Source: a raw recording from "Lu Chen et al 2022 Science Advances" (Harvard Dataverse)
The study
Six awake, head-fixed C57 mice on a wheel were filmed by a behaviour camera and a one-photon Inscopix miniscope (20 Hz) in sessions of air, heat or von Frey stimuli to the face, with whiskers intact or trimmed. The authors' code scores stimuli, whisking and wiping. Other mice had fibre photometry.

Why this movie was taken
It is one session of that collection: mouse c2h3, whiskers intact, noxious hand-held 0.4 g von Frey pokes (under 1 s) to the whisker pad every 20-30 s. Poke times were not deposited; the tool or a fingertip may enter the camera view. Synapsin-GCaMP6f reports calcium in layer 2/3 of barrel cortex, around the C2 barrel. Large left panel: smoothed local dF/F, broad background changes subtracted (black = each pixel's 30th percentile, white = +4.9%); vessel outlines can come from motion or blood volume. Top right: raw fluorescence, same field, half size. Bottom right: camera view; whisk cycles are not resolved. Brain panels are rigidly motion-corrected, contrast fixed. The excerpt has 160 frames of 0.2 s (means of 4), 117-149 s of a 19-min recording, not chosen for its content. Camera sync is approximate; sub-second lags are unreliable. Pixel size unknown.

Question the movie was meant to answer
How, if at all, does calcium activity in this cortical field vary over time, and does it relate to face stimulation or the mouse's movements?

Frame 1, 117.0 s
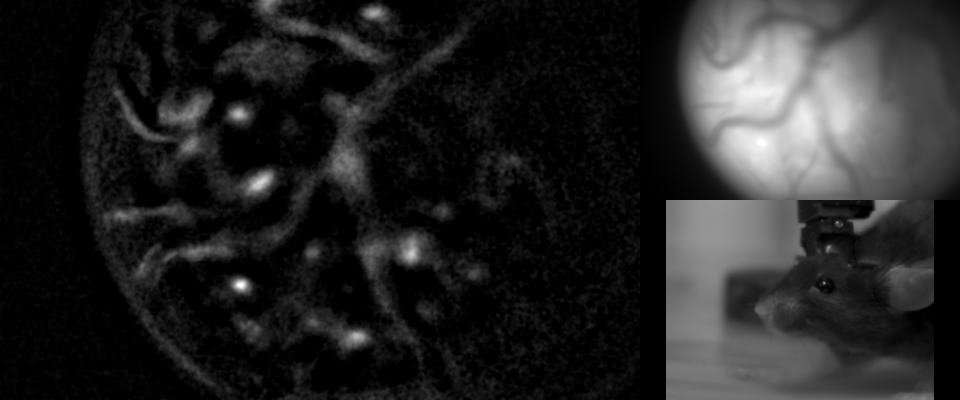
Layer 2/3 of barrel cortex receives whisker-pad touch through the trigeminal nerve, brainstem and thalamus, mostly relayed by layer 4, and combines it with signals about whisking and arousal from motor cortex and neuromodulatory fibres. Its pyramidal cells are known to fire sparsely. When one spikes, calcium enters through voltage-gated channels, binds GCaMP6f and raises its fluorescence within roughly a tenth of a second; the signal then fades over several tenths as calcium is pumped out, longer after a burst. The synapsin promoter labels neurons generally, so inhibitory cells may contribute too. The session asks whether brief noxious pokes to the pad, or the mouse's own movements, recruit these cells.

At this moment a sparse subset is active: some seven or eight compact, soma-like spots stand above their own baselines, scattered between the surface vessels, while most of the field is quiet. Without synchrony across the field, this looks like ongoing activity rather than a population response. The branching bands follow the pial vessels in the raw view, so they probably reflect blood volume or slight brain motion, not spiking. The mouse faces forward with its eye open and forepaws away from its face, and no filament or fingertip is in view, although a poke just beforehand cannot be excluded.

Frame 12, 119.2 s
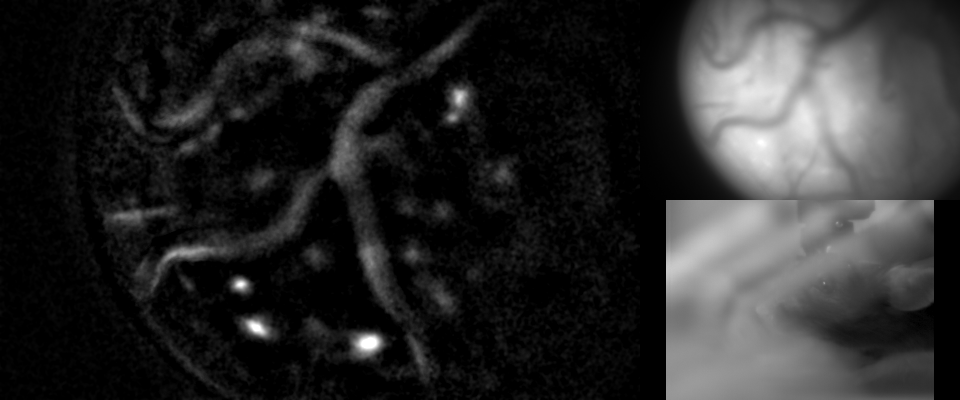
The active subset of layer 2/3 cells turns over, without the whole field being recruited. Several upper and central cells fade, while a closely spaced pair across the main vessel appears by 117.8 s and stays active. Two cells near the lower edge strengthen, and another there stays bright throughout. Signals lasting over a second probably reflect repeated spiking, since single-spike GCaMP6f transients fade sooner.

The mouse's forepaws keep changing position and its trunk shifts around 118.0 s, probably stepping on the wheel. An out-of-focus object, most likely the experimenter's hand, enters in front of the snout at 119.0 s and sweeps across the face at 119.2 s. The pair's rise precedes it by over a second, so a poke from this approach cannot explain it; movement or ongoing activity could. Contact with the pad is hidden.

The pial vessels brighten across their full width until 118.8 to 119.0 s, without displacement in the raw view. That fits less blood absorption better than sideways motion, and is not evidence of spiking.

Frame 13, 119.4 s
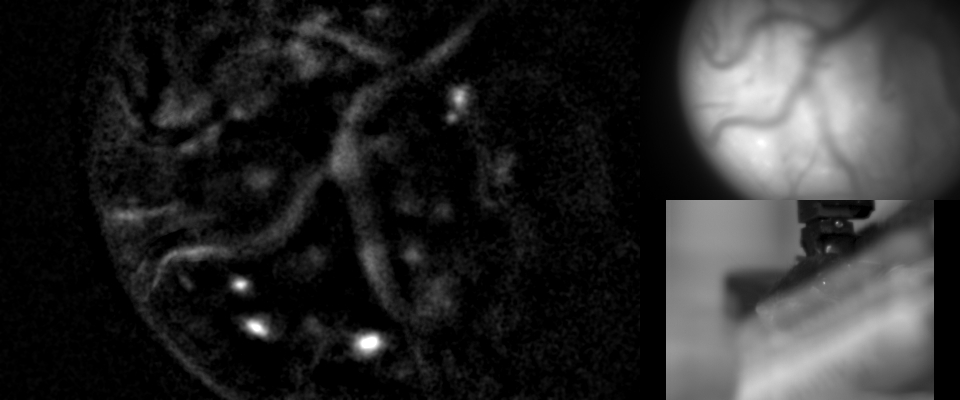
The layer 2/3 population shows no new recruitment as the object, probably the experimenter's hand, moves across the face. The three strong cells near the lower edge stay active at almost unchanged brightness and the pair across the main vessel eases only slightly, so they carry over activity that began before the hand arrived. GCaMP6f rises fast enough for a strong touch response to start showing within one 0.2 s frame, but contact with the pad is hidden and camera sync is loose, so this neither shows a failed response nor proves that no poke occurred.

The pial vessels lose part of their extra brightness, most along the upper arching vessel, continuing a fall that began just before. Their outlines do not move in the raw view, so the vessels are probably filling again and absorbing more light, as pial vessels are known to do shortly after movement or arousal; the fading says little about spiking.

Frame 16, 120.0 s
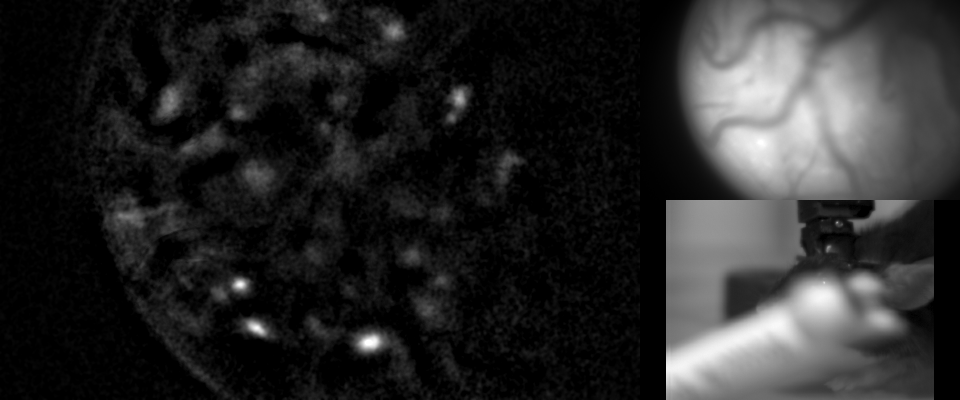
A few more layer 2/3 cells become weakly active while the established ones continue, so recruitment stays sparse. One cell near the upper edge emerges by 119.8 s and is clearer at 120.0 s, and another at the upper left becomes more compact and brighter. The three lower cells and the pair across the main vessel ease only slightly, which probably means continued spiking, since calcium should otherwise be clearing.

The hand clears the face at 119.6 s, showing an open eye and no wiping or obvious flinch, then returns over the cheek and hides the pad by 120.0 s. The upper cell starts to rise while the snout is still visible and no filament can be seen, so touch is unproven; whisker deflection, arousal or ongoing activity could also drive it.

The pial vessels fade smoothly over about 0.6 s until almost lost, without moving in the raw view. A gradual return of absorbing blood after the stepping and the hand's arrival explains this well.

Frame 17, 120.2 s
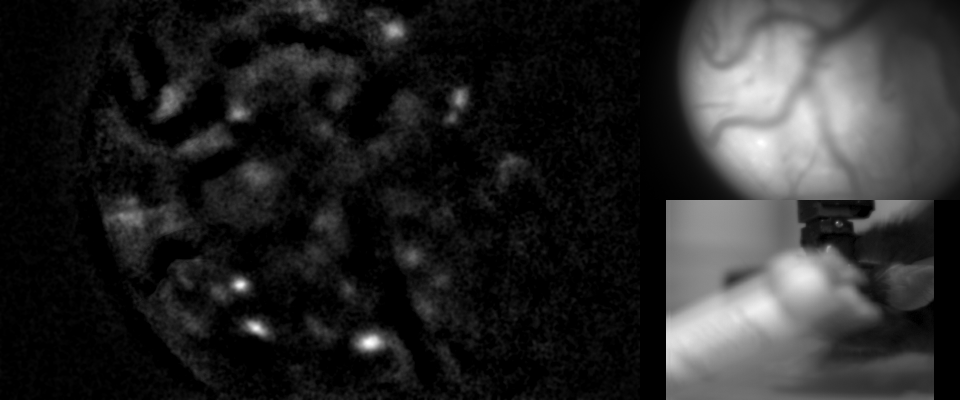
Layer 2/3 gains brightness in two cells as the hand shifts over the face. The recently recruited upper-edge cell and a cell between the upper vessel loops both strengthen within 0.2 s, while the three lower cells and the pair across the main vessel persist or ease slightly, probably through continued firing. The hand hides the snout and pad while moving slightly upward and forward, so whisker contact or a poke could be happening unseen. The upper-edge cell was already climbing, so the step cannot be tied to this movement, and no field-wide rise follows in this frame.

The pial vessels go from nearly lost to darker than the tissue beside them, and a dark rim appears along the lower-left edge of the field. The raw view shows no measurable displacement at this step and the vessels darken as a continuation of a second-long trend, so vessel filling explains them better than a brain shift. Diffuse patches beside the darkened vessels are weak evidence of spiking.

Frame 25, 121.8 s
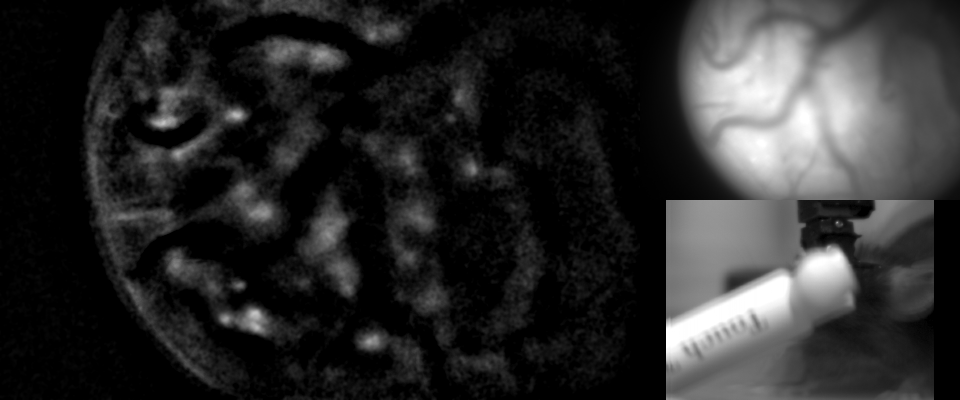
Layer 2/3 activity broadens under the held tool, and the whole field brightens with it. Established lower cells largely persist at first, while the cell between the upper loops climbs to become the strongest by 121.2 s. By 121.2 s the lower-left cell has gained active neighbours, and by 121.6 to 121.8 s a central cell, another beyond the main vessel and several diffuse patches have brightened, while the upper-edge cell and the pair fade. From 121.0 to 121.8 s raw fluorescence rises about 7% across all parts of the field. Background subtraction hides that common rise; neuropil and out-of-focus calcium, perhaps through touch, arousal or movement, could cause it.

The "hand" of my earlier notes now includes a handle printed "Touch", almost certainly the von Frey tool. It rests nearly still from 120.8 to 121.6 s, with contact hidden. At 121.8 s the chest drops forward, the back outline falls away and the ear blurs, an abrupt reaction that makes a poke about then plausible. Recruitment begins before it, and fine lines above the handle, probably whiskers, suggest whisking could contribute.

The pial vessels darken until about 121.0 s, which suggests increased blood volume, and lose that darkness by 121.8 s without measurable displacement.

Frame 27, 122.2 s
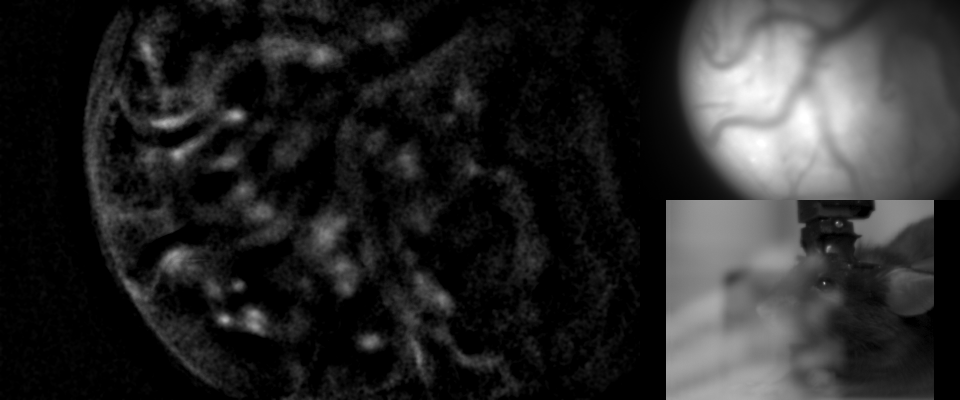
Layer 2/3 keeps a raised overall signal while its individual patches weaken, as the mouse reacts and the tool leaves. Several diffuse patches beyond the main vessel and the broad upper patch fade within 0.4 s, and the compact lower cells dim modestly, probably as firing eases. Raw fluorescence across the field nevertheless stays about 6 to 7% above its level at 121.0 s, so the population has not fallen back. Thin bright lines sharpen along the upper-left vessel loops and lower branches as the vessels lose their darkness. The whole image moves too little to explain them, although local tissue movement at the vessel edges remains possible.

At 122.0 s both forepaws are bunched beneath the chin with the neck drawn in; by 122.2 s the tool smears away and the open eye is visible again. Such hunching with lifted paws, just as the tool is withdrawn, is what a noxious poke would be expected to provoke. In another mouse of this collection, the filament visibly bends against the face near 122 s and is withdrawn at once. A poke around 121.8 to 122.0 s is therefore likely here, though contact is hidden and a wipe cannot be confirmed.

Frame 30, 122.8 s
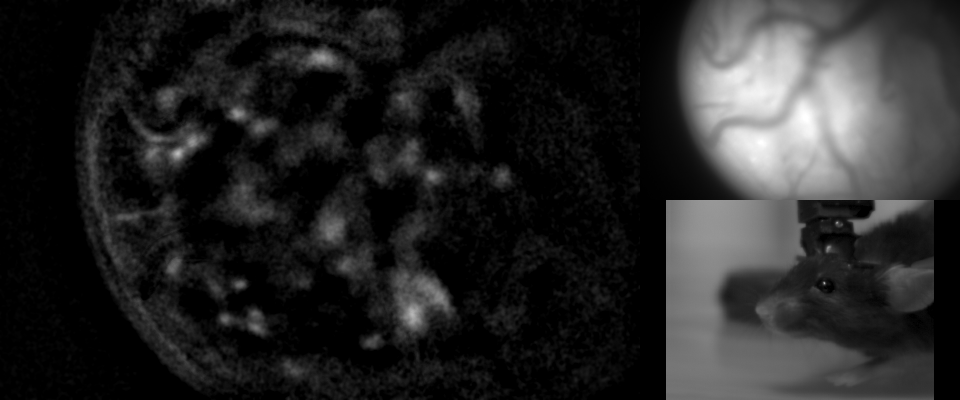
Layer 2/3 activity shifts to a new local group as the tool leaves and the mouse changes posture. Beside and over the lower vessel branch, a diffuse patch brightens from 122.2 s and by 122.8 s has a strong compact core, while two small spots appear beyond the main vessel. The lower-left cells, their neighbour nearer the branch and the upper-edge cell dim, so their firing has probably eased and calcium is clearing. Raw fluorescence across the field peaks at 122.4 s, about 8% above its level at 121.0 s, and has begun to fall by 122.8 s. This brief common rise accompanies the tool's withdrawal and the mouse's reaction; calcium in neuropil is a likely source, though blood volume and movement can also change it.

The face is unobstructed by 122.4 s, with the eye open. The forequarters, still bunched under the chin, then stretch and lower, and a forepaw lies beneath the chin by 122.8 s. No wipe is visible once the face is clear, so the mouse seems to pass from a hunched, defensive posture into stepping. The new patch could reflect movement, arousal or a delayed response to a likely poke.

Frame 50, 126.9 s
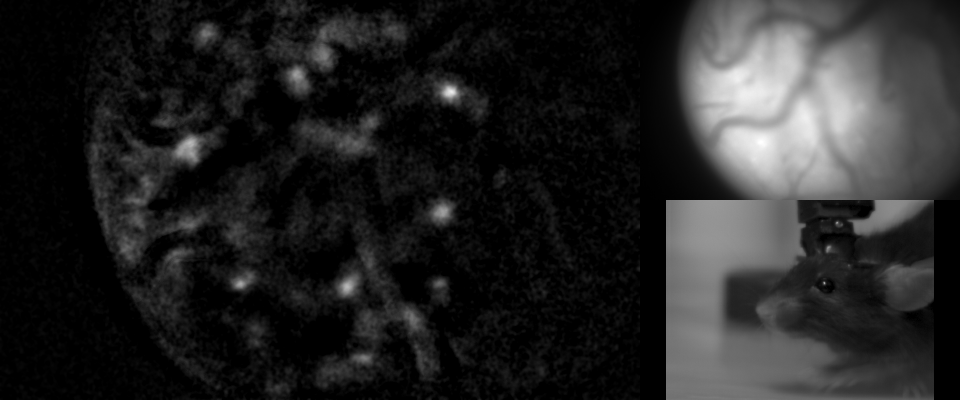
The active layer 2/3 subset turns over cell by cell while a slower vascular-like signal passes through the field. The pial vessels darken across their full width by 123.4 s, stay dark at 124.2 s, then fade over about two seconds until the lower branch is slightly brighter than tissue. The raw vessels show no obvious displacement, so this probably reflects a blood-volume rise after the mouse's abrupt movement and stepping, as locomotion is known to dilate cortical arteries in mice (PMC7556878). Raw fluorescence across the field dips as the vessels darken and recovers by about 125 s, so blood absorption may dim the tissue as well. Background subtraction can also brighten tissue beside dark vessels, making those bands poor evidence of spiking.

Compact cells follow their own timing. One between the lower branches strengthens by 124.8 s and persists. One beyond the main vessel climbs to a strong peak around 125.5 to 126.5 s, at the same site as the brighter member of the early pair, so this site fires again with no tool in view. The core beside the lower branch lasts until about 125.5 s, then weakens.

The mouse's forepaws change position repeatedly, probably stepping, without a visible tool or wipe. The late recruitment therefore fits movement or ongoing activity better than a direct touch response.

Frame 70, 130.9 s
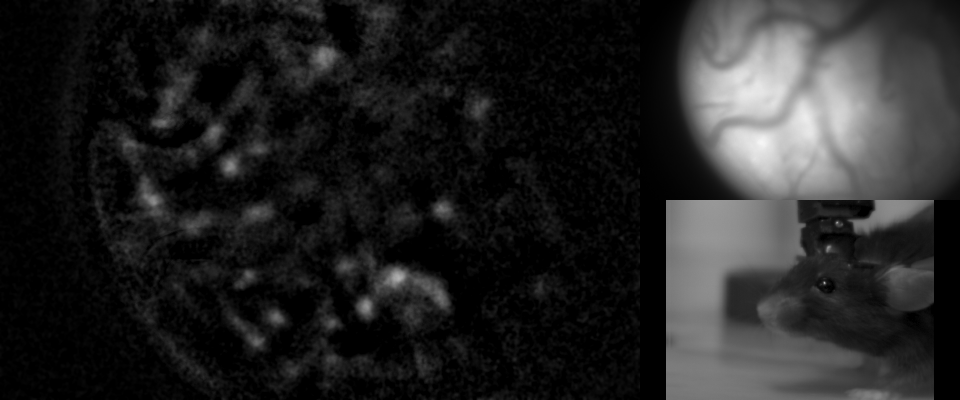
Layer 2/3 activity passes among neighbouring cells while a second vascular-like wave crosses the field. The cell between the lower vessel branches weakens by 127.5 s. A distinct neighbour nearer the branch is bright by 128.3 s and persists to 130.9 s. A lower-left group emerges around 128.9 s and a cell below the upper-left vessel by 130.3 s, while the cell beyond the main vessel fades. These staggered, local changes argue for separate firing histories rather than one synchronous response. The curved patch over the lower branch at 130.3 to 130.9 s is less certain, despite its compact core.

The pial vessels go from slightly bright at 127.5 s to fully dark at 128.9 s, about five seconds after the previous darkening, then recover unevenly, with the upper-left loop last. Repeated movement-linked blood-volume changes or spontaneous vasomotion could explain this, though a shifting rim leaves motion or focus possible.

The forequarters and paws keep changing position, probably stepping, with no tool or wipe visible, so ongoing activity or locomotion remains likelier than touch.

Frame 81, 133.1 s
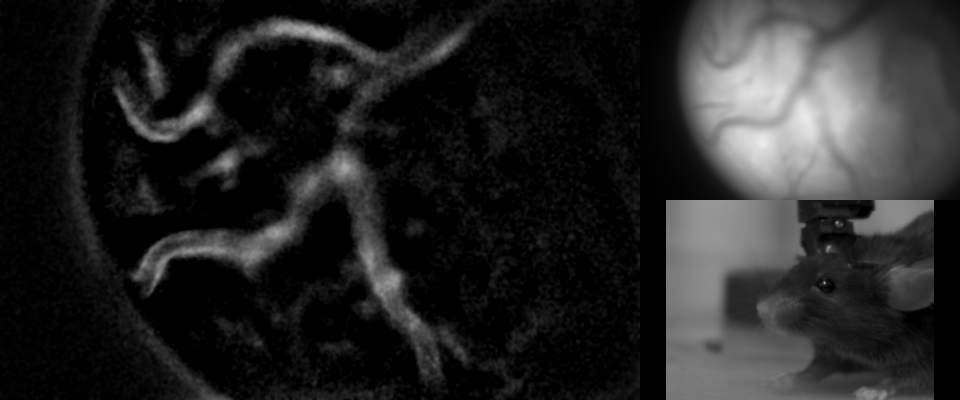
Layer 2/3 recruitment contracts as the mouse stops, and the whole field dims with it. The two cells beyond the main vessel fade by 132.3 s and the lower-left group weakens, so their firing has probably eased and calcium is clearing. Raw fluorescence falls by about 7% everywhere between 131.5 and 132.5 s. The vessels absorb less light over the same period, which should brighten the view, so falling neuronal calcium is the likelier cause. Neighbours between the upper vessel loops stay active, as does the core on the lower branch until at least 132.7 s. Background subtraction can darken tissue beside bright vessels, so some local fading may be only apparent.

From 131.3 s the pial vessels reverse from dark to bright along whole branches, peak near 131.8 s, ease, then climb again from 132.5 s and are still brightening at 133.1 s. Their outlines shift by too little to explain this, so falling blood volume after stepping is the best account, with brightness of the surrounding tissue adding the dip.

By 131.7 s a forelimb is planted, and a small object on the wheel then stays put ahead of it, so the wheel has stopped. Fine whiskers appear above the snout around 132.1 s, held still enough to be seen, and no poke or wipe is visible.

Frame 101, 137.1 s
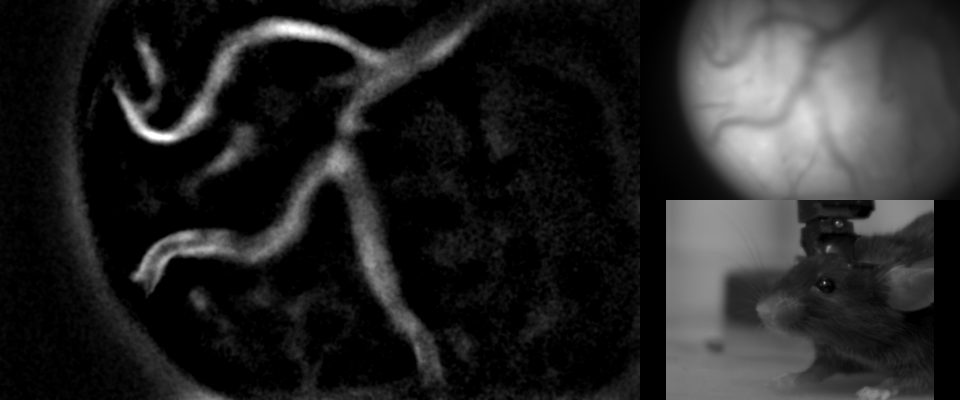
Layer 2/3 settles into a sparse, low-activity state while the mouse stays still, with its forelimb, paws and the object ahead unmoved throughout. Raw fluorescence across the field drifts to its lowest level so far, about 5% below that at 133.1 s, although paler vessels show less blood absorption; this supports a real fall in overall calcium. The core on the lower branch weakens and the cell near the upper vessel junction fades, so both have probably eased their firing. Activity continues locally: between the upper loops, a second spot brightens by 135.7 s beside the established cell and outshines it at 136.5 s, before the two become comparable. A lower-left cell rises from 134.5 s and dims by 137.1 s. These staggered changes, without visible touch or stepping, fit ongoing activity.

The pial vessels strengthen until about 136 s, dip slightly and stay bright. That persistence, with no change in brain position during the pause, favours a lower resting blood volume. Bright vessels also raise the local background, so weak cells beside them may be hidden by subtraction. Fine whiskers remain distinguishable at 137.1 s despite the 0.2 s averaging, suggesting they are held fairly still rather than whisking vigorously.

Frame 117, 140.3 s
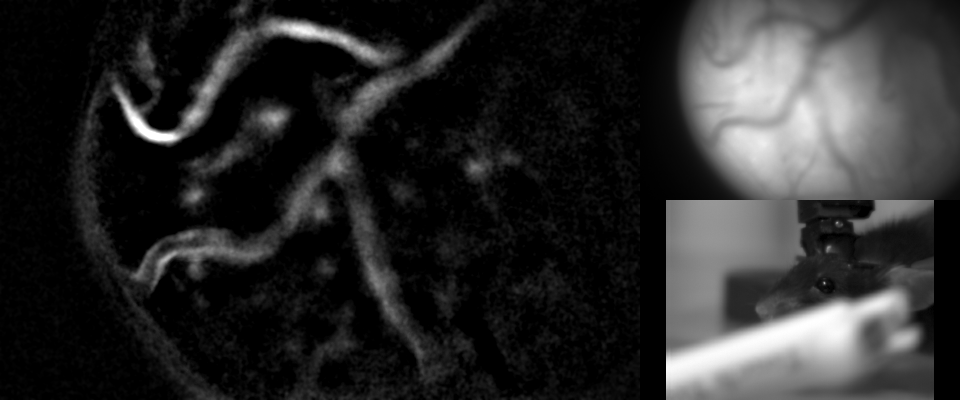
Layer 2/3 leaves its quiet state after a small body and whisker movement, before the tool appears. From 138.1 to 138.7 s, compact spots emerge below the patch between the loops, beneath the lower-left vessel and beside the branch point. Most persist at 139.3 s after the vessels, which dim briefly at 138.5 to 138.7 s, regain contrast, so local firing explains them well. Cells beyond the main vessel follow, one by 139.3 s and others by 139.7 to 140.3 s. Raw fluorescence across the field also climbs by about 9% from 137.1 to 139.7 s, a common rise that the local view removes.

Between 137.5 and 137.7 s the fine whiskers drop from view, the paws stir and the object on the wheel shifts a little toward the mouse; the whiskers return by 138.1 s. A brief whisking bout with a posture adjustment may therefore have driven the recruitment, directly or through arousal. The vessel dip follows by about a second, as expected of a small blood-volume response. The wheel shifts again and the forelimb lifts from 139.5 to 139.9 s, before the tool is first seen at 140.1 s. By 140.3 s the tool covers the lower face and the back looks raised, suggesting bracing. Contact is hidden, and several earlier spots are already weaker.

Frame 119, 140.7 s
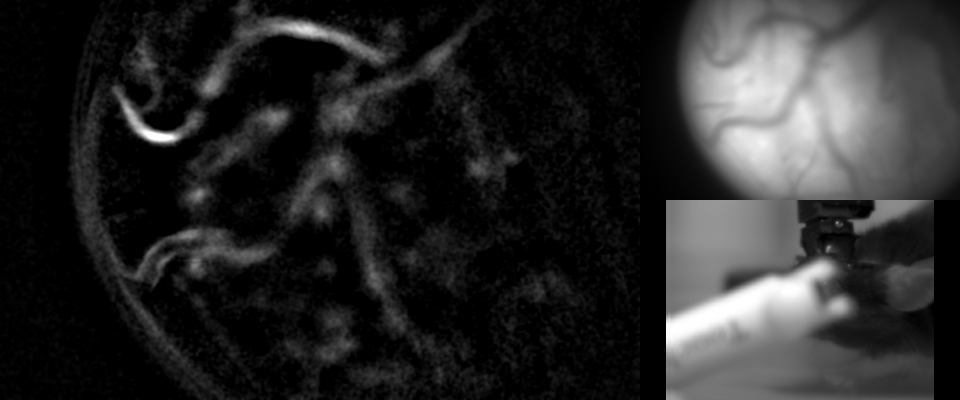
Layer 2/3 activity rises modestly and locally as the tool sweeps up over the face, without becoming a field-wide response. The cells beneath the lower-left vessel and beside the branch point brighten slightly, and a diffuse group between the lower branches strengthens by 140.7 s. The spots beyond the main vessel largely hold their signal, although one nearer the branch point rises only briefly. Because these cells were already active before the tool appeared, this looks more like added firing in an existing subset than a new touch-driven ensemble.

The tool moves fast at 140.5 s, then its end lies across the eye and cheek by 140.7 s. A poke or whisker deflection is plausible, but the snout and pad are hidden.

The main trunk and descending branch lose contrast over 0.4 s while the upper-left loop fades less. The vessels hardly move in the raw view, so early vessel filling, following the mouse's stirring and the tool's arrival, is the likeliest cause; rising tissue calcium would add little, since the field brightens by only about 1%. Diffuse patches beside fading vessels remain weaker evidence of spiking than the compact cells.

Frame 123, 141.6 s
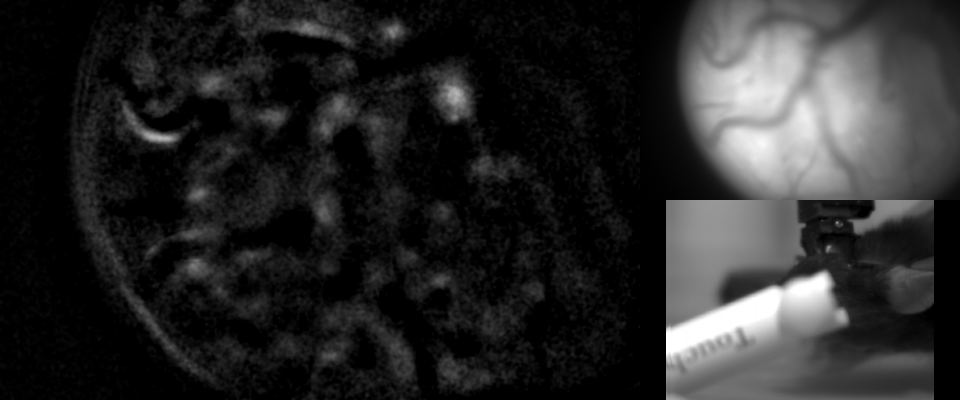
Layer 2/3 now recruits a strong local focus under the held tool. Beyond the main trunk, a patch that is faint at 140.9 s grows through 141.2 s to become the brightest neural signal by 141.6 s, while a compact upper-edge cell, probably the one active during the earlier tool visit, rises alongside it. The steady climb fits accumulating calcium from repeated spiking. The focus lies where the closely spaced pair was active from 117.8 s, before the first tool entry, and where one cell peaked near 126 s with no tool present. The site is therefore not selective for touch, and its breadth probably reflects the two neighbours together with their neuropil.

The tool settles beside the face from 140.9 s, making touch or whisker deflection a candidate here, but the pad is hidden and arousal or ongoing firing could equally drive a site that is often active.

The trunk and lower branch fade progressively, turning dark by 141.6 s, without obvious displacement in the raw view. The field's overall brightness barely changes, so vessel filling explains this better than rising neuropil calcium. The weaker patches bordering darkened vessels could be subtraction effects, unlike the strong focus, which began earlier.

